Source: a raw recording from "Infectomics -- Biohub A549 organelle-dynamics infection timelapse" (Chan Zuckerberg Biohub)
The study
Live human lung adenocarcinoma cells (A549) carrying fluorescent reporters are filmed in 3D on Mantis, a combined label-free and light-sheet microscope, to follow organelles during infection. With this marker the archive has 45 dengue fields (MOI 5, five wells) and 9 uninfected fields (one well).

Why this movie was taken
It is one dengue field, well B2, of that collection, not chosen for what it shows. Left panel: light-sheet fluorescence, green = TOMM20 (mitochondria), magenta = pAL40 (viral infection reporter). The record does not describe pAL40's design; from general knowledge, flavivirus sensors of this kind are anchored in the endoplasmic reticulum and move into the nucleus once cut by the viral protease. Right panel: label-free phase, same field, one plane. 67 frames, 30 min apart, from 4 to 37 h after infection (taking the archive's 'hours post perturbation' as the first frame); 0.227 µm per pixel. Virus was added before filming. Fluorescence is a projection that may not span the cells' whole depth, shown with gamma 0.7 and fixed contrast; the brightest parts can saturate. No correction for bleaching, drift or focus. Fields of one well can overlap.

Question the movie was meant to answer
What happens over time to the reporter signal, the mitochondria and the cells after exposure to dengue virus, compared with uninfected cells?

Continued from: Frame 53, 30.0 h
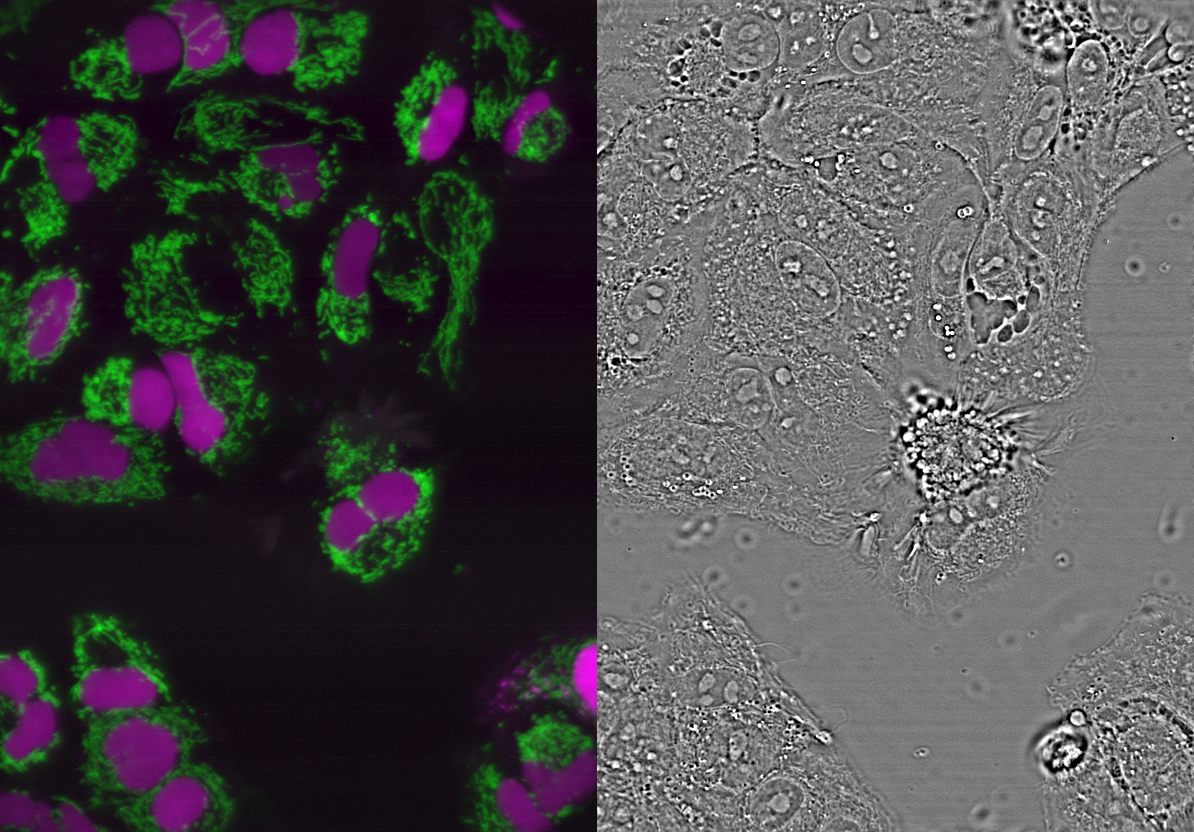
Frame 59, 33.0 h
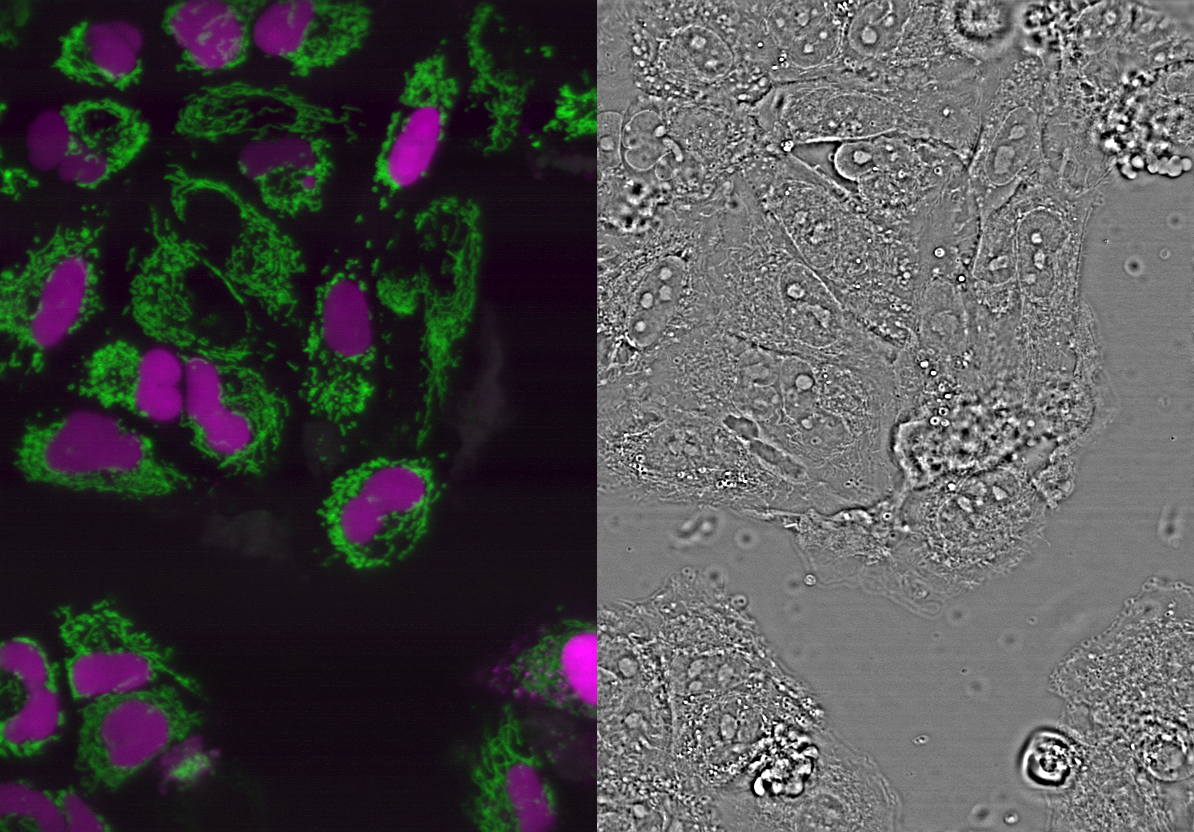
Death claims more cells in this interval, while other stressed cells recover. The binucleate cell is dead: its blebbed clump spreads into a coarse vesicular sheet by 30.5 h, its last TOMM20 and pAL40 fade by 31 h, and no daughters appear. A pAL40-positive cell in the lower-right group takes a similar path: ringed by vacuoles at 30–30.5 h, it loses its filled nucleus by 30.5 h, its TOMM20 fades to specks by 31.5–32 h, and no daughters form, so leakage of a dying cell is likelier than mitosis. In the lower-left group, a cell with nuclear pAL40 blebs at 31 h and loses its filled nucleus by 31.5 h. It remains a shrunken clump with residual TOMM20, which favours apoptosis. At the upper-right edge, another pAL40-positive cell becomes a blebbed mass after 32 h, though mitosis is still possible there.

The reporter-poor neighbour clears its vacuoles by about 32.5 h and keeps its small TOMM20 patch, and a vacuolated pAL40-positive cell in the upper-left island also clears by 33 h with its nucleus still filled. Vacuolation is therefore reversible and does not commit a cell to death.

Most survivors keep filled nuclei and tubular mitochondria. Uninfected fields show few dead remains and no comparable vacuolation at these hours, so the deaths fit dengue cytotoxicity; crowding, phototoxicity or reporter load may still add to it.

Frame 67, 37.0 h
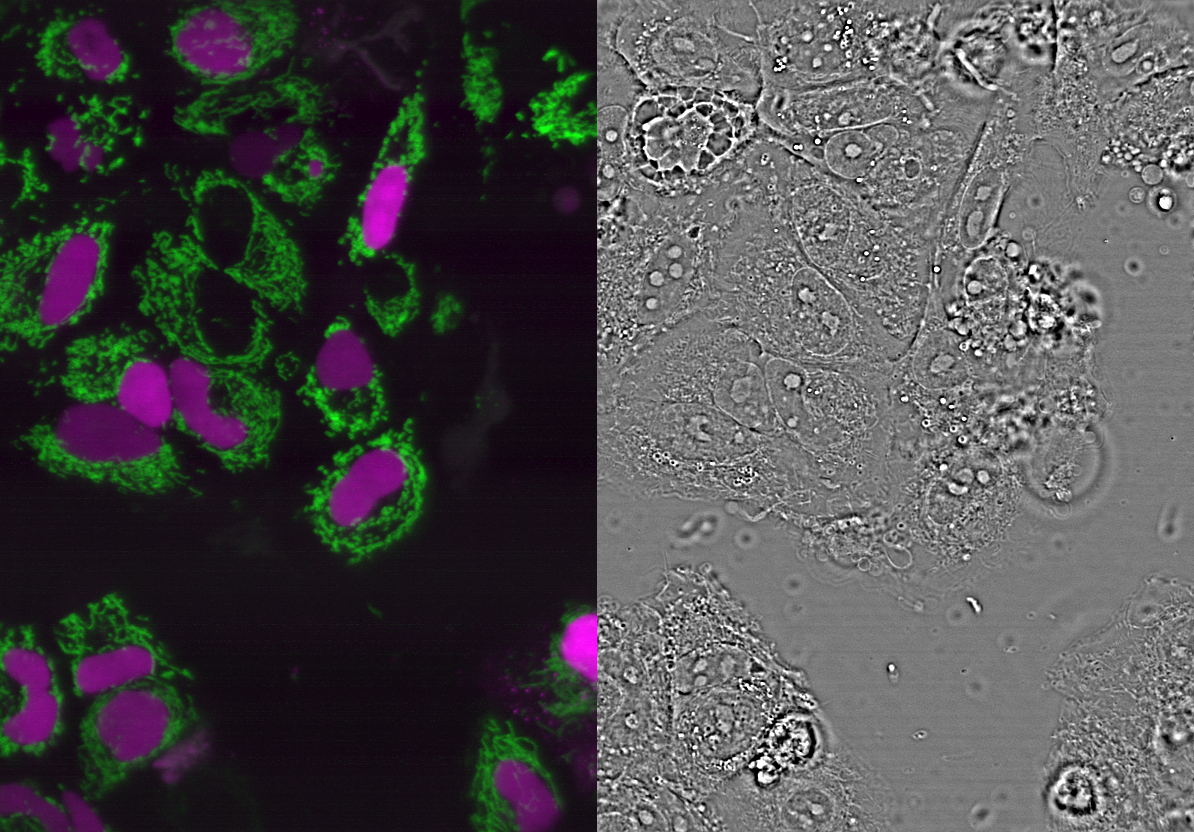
Vacuolation and death continue unevenly, and survivors keep pAL40 nuclear. One upper-left cell with a lobed, pAL40-filled nucleus vacuolates from 34.5 h. By 37 h large vacuoles ring its scalloped nucleus, and its mitochondria are separate, thickened pieces. Swollen ER is one possible source; this resembles the binucleate cell before its death, though rupture is not yet seen. In contrast, the cell above the old dead remains vacuolates around 35 h, then largely clears and regathers its short mitochondria.

A pAL40-positive cell at the island's upper edge rounds up by 35 h with dim reporter throughout. It then loses nearly all signal, leaving faint strands and no visible daughters, which favours death over mitosis.

Reporter-poor neighbours at the free edge contract into blebbed bodies by 36.5 h. One keeps a TOMM20 ring, the other only a small patch; their infection status is unknown.

Elsewhere mitochondria remain extensive, so reporter relocation preceded these changes by many hours without predicting each cell's fate. Uninfected cells filmed to the same hour keep pAL40 in the cytoplasm and do not vacuolate this way, so both changes go with dengue exposure, although those controls come from a single well.

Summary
These A549 cells relocated pAL40 from cytoplasm to nucleus, kept dividing for many hours, then died or vacuolated unevenly. At 4 h the reporter was mainly cytoplasmic and mitochondria were largely tubular. Nuclear gain began by 7.5 h and was widespread by 9.5–11 h; the binucleate cell's nuclei had doubled their signal by 7.5 h and outshone its cytoplasm by 9.5 h. If pAL40 is an ER-anchored sensor, viral protease could have freed a soluble fragment with a nuclear import signal. Most nuclei filled without division. Between about 12 and 22 h several reporter-positive cells divided; their nuclear pool dispersed and refilled daughter nuclei, while mitochondria broke into short pieces, as is normal in mitosis.

Deaths began by 12–15 h. The brightest cell collapsed at 22 h, and the binucleate cell vacuolated from 27 h and died by about 30 h. More cells vacuolated or died through 37 h, but many survivors kept filled nuclei and extensive mitochondria. Cells with almost no reporter kept dark nuclei, so their infection status is unknown.

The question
The reporter's change is clear: cytoplasmic at 4 h, nuclear in most expressing cells by 9.5–15 h, and still nuclear in survivors at 37 h. Against uninfected cells it is specific: in three uninfected fields, all from one well, pAL40 stayed cytoplasmic to 37 h, with at most two filled nuclei counted in any sampled frame, against about 15–25 here from 14 h on. Two dengue fields from other wells switched in the same way, a few hours later and less completely. The timing is not unusual, since a similar ER-anchored dengue reporter began moving at about 8 h [PMC9640912]. Mitochondria did not collapse generally; relocation preceded the later changes by many hours, and separate, thickened pieces at 37 h were mainly in stressed cells. TOMM20 dimmed by about half, but it dimmed in uninfected fields too, so this need not be viral. Vacuolation and death rose late (27–37 h); vacuolated cells also appeared in the other dengue fields but not in the uninfected frames examined, where dead remains were few. Nuclear pAL40 alone did not predict which cell would die.

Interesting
1. Nuclear pAL40 spilled at mitosis and refilled daughters about half an hour after they formed. This suggests a soluble, import-competent fragment, and warns that mitotic cells can be miscounted as reporter-negative. I am fairly confident. A chromatin marker with minute-scale imaging, plus a mutant lacking the import signal, would test it.

2. Vacuolation was reversible in a reporter-poor neighbour and in at least one pAL40-positive cell, yet preceded the deaths of the binucleate cell and a lower-right cell. It could be a stress state with a recovery point, from swollen ER, as in Zika-infected cells [PMC6971992], or macropinosomes. Reversal is well supported; source is a guess. An ER-lumen marker and fluid-phase dextran would distinguish these.

3. Heavy blebbing at 4 h did not doom a cell: the upper blebbed cell divided at 14–15 h, and the lower one flattened by 22.5 h and survived to 37 h. The lower cell's nucleus was already partitioned at 4–8 h, looked single when it filled, then showed two lobes and later one curved body, without losing reporter. Survival is fairly certain; whether the lobes are connected is not. Three-dimensional lamin imaging and photobleaching one lobe would test this.

